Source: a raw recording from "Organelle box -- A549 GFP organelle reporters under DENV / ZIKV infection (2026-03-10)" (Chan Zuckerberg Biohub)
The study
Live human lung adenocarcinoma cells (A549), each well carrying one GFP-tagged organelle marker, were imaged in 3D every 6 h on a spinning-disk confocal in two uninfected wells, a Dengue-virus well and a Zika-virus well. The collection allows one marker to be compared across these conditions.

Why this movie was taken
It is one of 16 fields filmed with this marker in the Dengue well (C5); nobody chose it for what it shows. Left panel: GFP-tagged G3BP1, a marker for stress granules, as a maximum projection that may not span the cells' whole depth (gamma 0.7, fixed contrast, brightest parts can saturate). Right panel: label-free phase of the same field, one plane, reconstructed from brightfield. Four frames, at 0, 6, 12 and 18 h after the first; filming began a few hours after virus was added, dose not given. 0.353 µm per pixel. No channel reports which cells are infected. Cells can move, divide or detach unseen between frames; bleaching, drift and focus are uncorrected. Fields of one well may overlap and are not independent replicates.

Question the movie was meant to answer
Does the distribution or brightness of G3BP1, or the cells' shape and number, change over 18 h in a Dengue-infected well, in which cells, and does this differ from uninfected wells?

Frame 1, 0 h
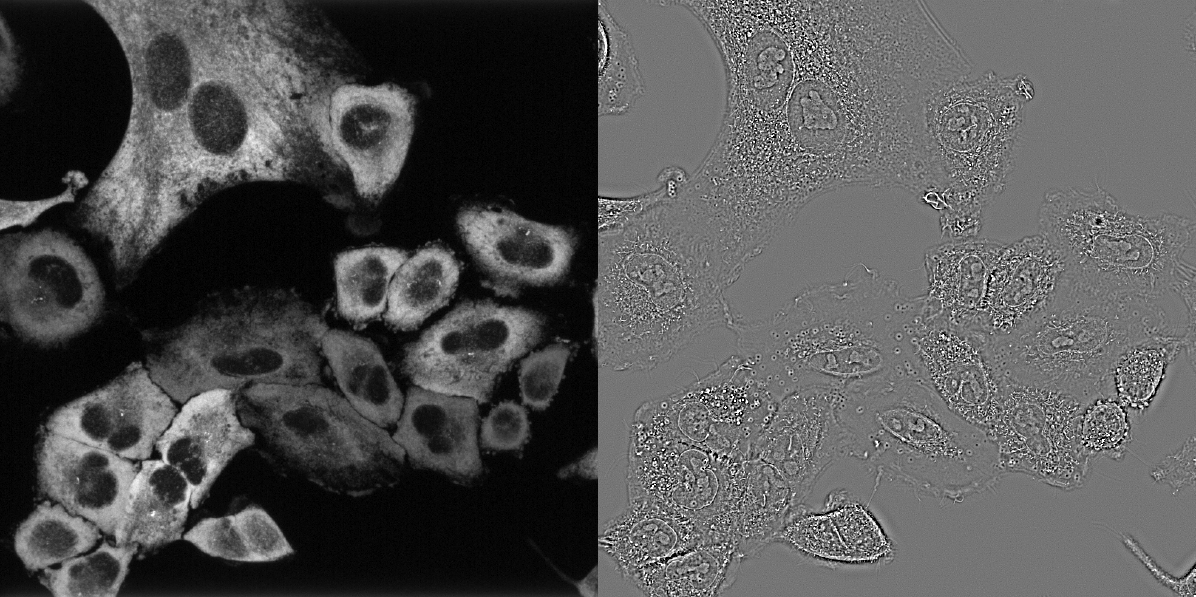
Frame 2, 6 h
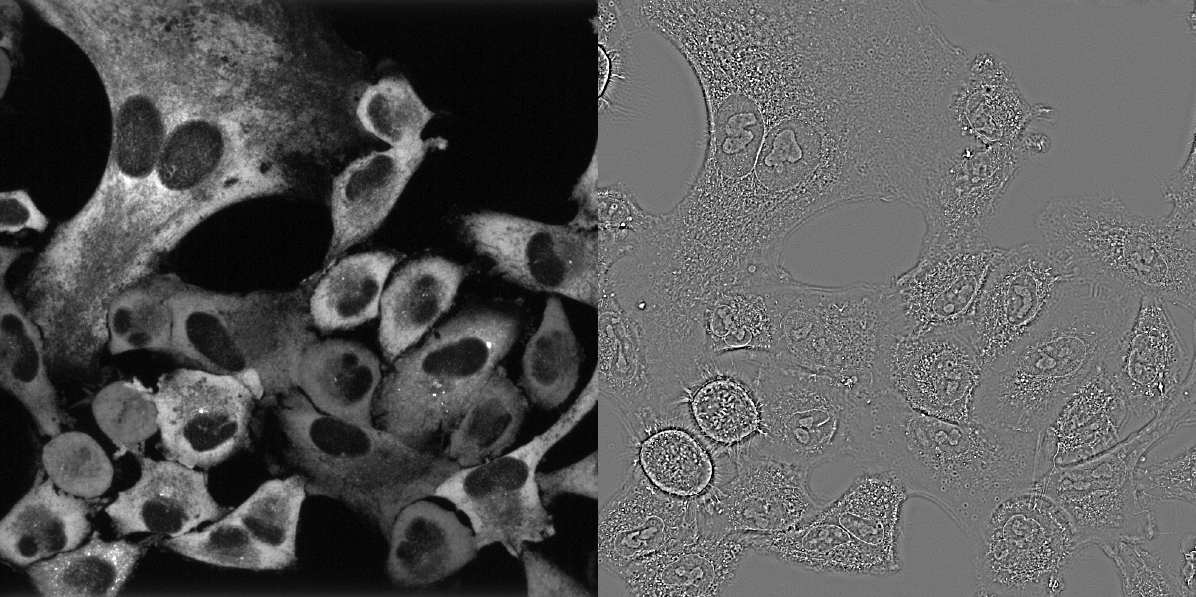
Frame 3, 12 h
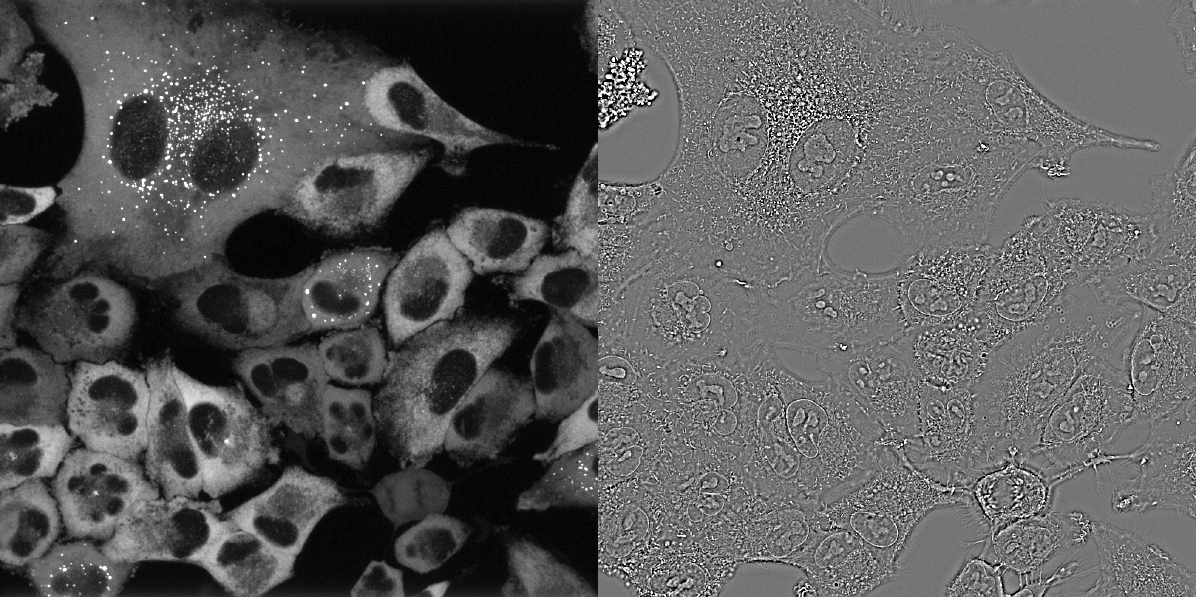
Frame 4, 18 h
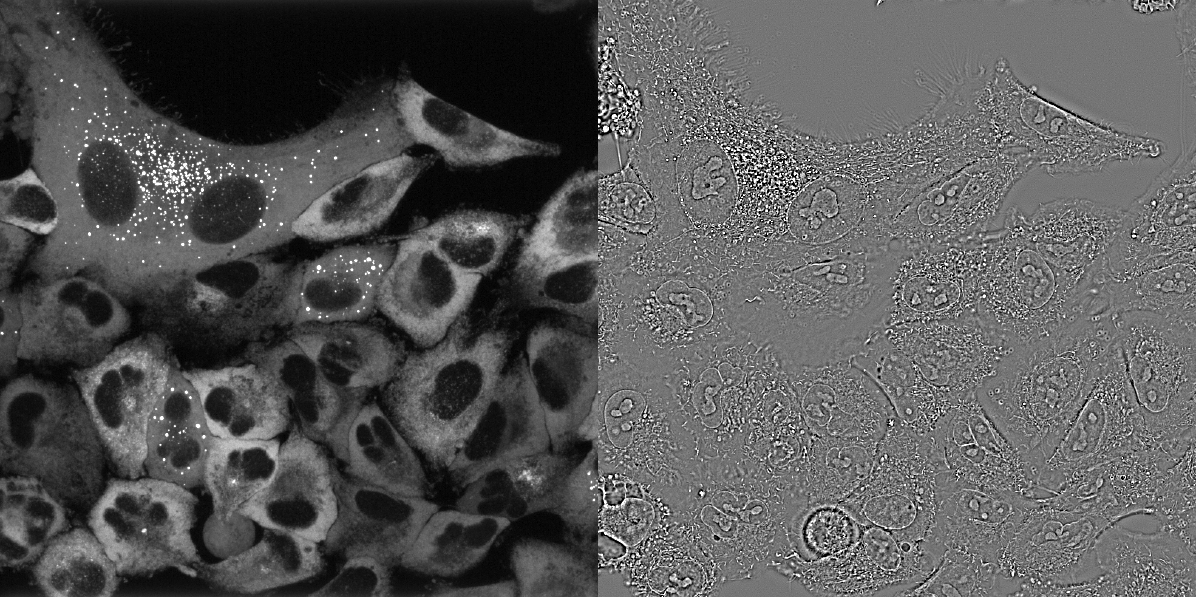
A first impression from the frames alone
A pale round zone cupped by the nucleus is followed by a bright G3BP1 mesh at the same place, while the nucleus becomes wedge-shaped. Frames: at 12 h the cell's nucleus is indented by a pale, round, fairly even G3BP1-containing zone. At 18 h a cell at about the same place has a bright, mesh-like patch against its nucleus, and nearby cytoplasm shows small dark holes. Notes report similar patches in other fields of this well and not in the uninfected fields compared. Established: dengue gathers its replication sites on perinuclear ER (PMC10754076), and a dengue non-coding RNA binds G3BP1 (PMC4081823). Inference: the patch may be a membrane-rich viral compartment that retains G3BP1, with the pale zone as an earlier form. This would be a different response from the foci, in a cell with no foci, as if G3BP1 were held at the compartment rather than condensed.

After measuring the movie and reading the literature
Stress-granule protein meshes beside nuclei in infected wells
In 13 cells across four fields of Dengue- and Zika-exposed wells, and in none scored in two uninfected fields, a stress-granule protein formed a bright mesh beside the nucleus at 18 h; in three of those 13 cells a smooth round zone had been scored there-abouts six hours earlier, though most such zones gave no mesh.

The tests that would identify this structure, viral protein or dsRNA, an ER marker, z-slices and frequent frames, cannot be run here, and two tests went against the first reader: the mesh is not where the zone was, and 9 of 12 zones were not followed by a clear mesh.

Flaviviruses gather remodelled ER on one side of the nucleus. In the index cell a smooth zone 9-10 µm wide indents the nucleus at 12 h, brighter than the thin cytoplasm (0.23 against 0.07-0.16). At 18 h an unsaturated reticulate patch lies against a wedge-shaped nucleus (0.29 against 0.04-0.07). Relative to the nucleus they are on opposite sides, about 16 µm apart. Unseen rotation or two structures could explain this.

The wider pattern is stronger. On shuffled crops with labels hidden, 18 h meshes were scored in 10 of 71 Dengue crops, 4 of 17 Zika and 0 of 46 uninfected. One Zika mesh was counted twice, leaving 13 distinct meshes; merging crops of neighbouring nuclear lobes gives 10/58, 3/14 and 0/35. Smooth zones at 12 h were 9 of 64 Dengue, 3 of 26 Zika and 0 of 34 uninfected. Cell-level p-values (0.012 for Dengue meshes after merging, 0.035 for zones) ignore shared fields; by field, 4 of 4 against 0 of 2 gives p=0.067. Foci partly reveal the condition to the scorer, and automatic detectors failed.

A strict zone preceded a mesh in three cells, one each in the main movie, DENV_2 and ZIKV_9; a DENV_8 pair was found by looking back. Many mesh cells have compact foci nearby, so a separate, focus-free response is not supported beyond the index cell.

The maximum projection could make a thick perinuclear region look bright in a flat cell, and may account for the 12 h brightness. It could also merge clustered granules into a patch. It does not readily explain why the mesh was absent from uninfected fields projected in the same way.

My best reading is a perinuclear replication compartment or aggresome-like cluster that comes to hold G3BP1. The nearest result is G3BP1 strongly co-localised with Zika dsRNA in fixed Huh7 cells. One-sided Zika compartments in A549 and main compartments in Zika and Dengue fit the position. What is left as new is the live order, zone then mesh, in three scored cells. Infection, identity and conversion remain untested.

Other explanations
1) Aggresome or stressed centrosome/Golgi region holding G3BP1 without viral RNA (about 20%). For: one-sided, dents the nucleus; Zika and West Nile induce aggresomes in A549 (PMC13288479). Against: nothing decisive; there, vesicles sit in the aggresome, so it overlaps with the leading reading.
2) Stress granules or RNase L-dependent bodies clustered at the centrosome and merged by projection (about 15%). For: most mesh cells have compact peaks around; A549 make such bodies (PMC10830107). Against: index cell has no visible foci, 1 peak, and a reticulate patch.
3) Thickness, projection or overlapping neighbour (about 5% for the mesh; about 30% for the 12 h brightness). For: thin cell, most other zones dim. Against: mesh texture; none in 46 uninfected crops under the same projection.
4) Ordinary lobed nuclei with an organelle-rich region. Dented nuclei are common in uninfected wells, so nuclear shape alone is no evidence; the strict zone and mesh were not scored there.

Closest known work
Nearest: PMC6613768 (opened). Zika, fixed Huh7, 24 h: G3BP1, diffuse in mock cells, strongly co-localises with dsRNA and partly NS5, and co-fractionates with replication complexes. Same: G3BP1 goes to replication sites. Left as new: a live view in Dengue- and Zika-exposed A549 with a smooth zone preceding a mesh in three scored cells.
PMC4081823 (opened): Dengue-2, Huh7; G3BP1 binds sfRNA and co-localises with viral RNA; no mesh in passages read.
PMC10754076 (opened): live ER clusters converge into perinuclear main compartments, 50-300 µm², Zika, and Dengue also replicates in them. A 9-10 µm zone is about 60-80 µm². ER marker, not G3BP1.
PMC13288479 (opened): Zika and West Nile, A549; one-sided replication vesicles in aggresomes; G3BP1 used to score stress granules in West Nile cells.
PMC13517270 (opened): toroidal Zika compartment round the centrosome; G3BP1 not found in passages read.
PMC10830107 (opened): G3BP1 condenses Zika and West Nile RNA; it is excluded from SARS-CoV-2 replication organelles, which shows that G3BP1 need not enter a compartment.
PMC11962251 (review, opened): cites Xia 2015, G3BP1 granules in Dengue-infected human lung epithelial cells; not found in the search, not read.

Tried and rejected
Three automatic bright-patch detectors fired on bright neighbours and cell edges in uninfected fields too (last one, 18 h: 5/24 and 5/21 uninfected; main 6/25, DENV_8 18/33, DENV_2 7/18, ZIKV_9 14/21), and the index mesh was not among its listed top hits, so they are not independent support. Phase correlation shifts were unreliable; first hand coordinates were misplaced and redone. Ring brightness round zone-cell nuclei was centred on the nucleus and does not measure the zone. Loose zones (9 crops, one uninfected at 0 h) and weak meshes (4 crops, all infected) were not counted. A second uninfected2 field hit the opening limit.

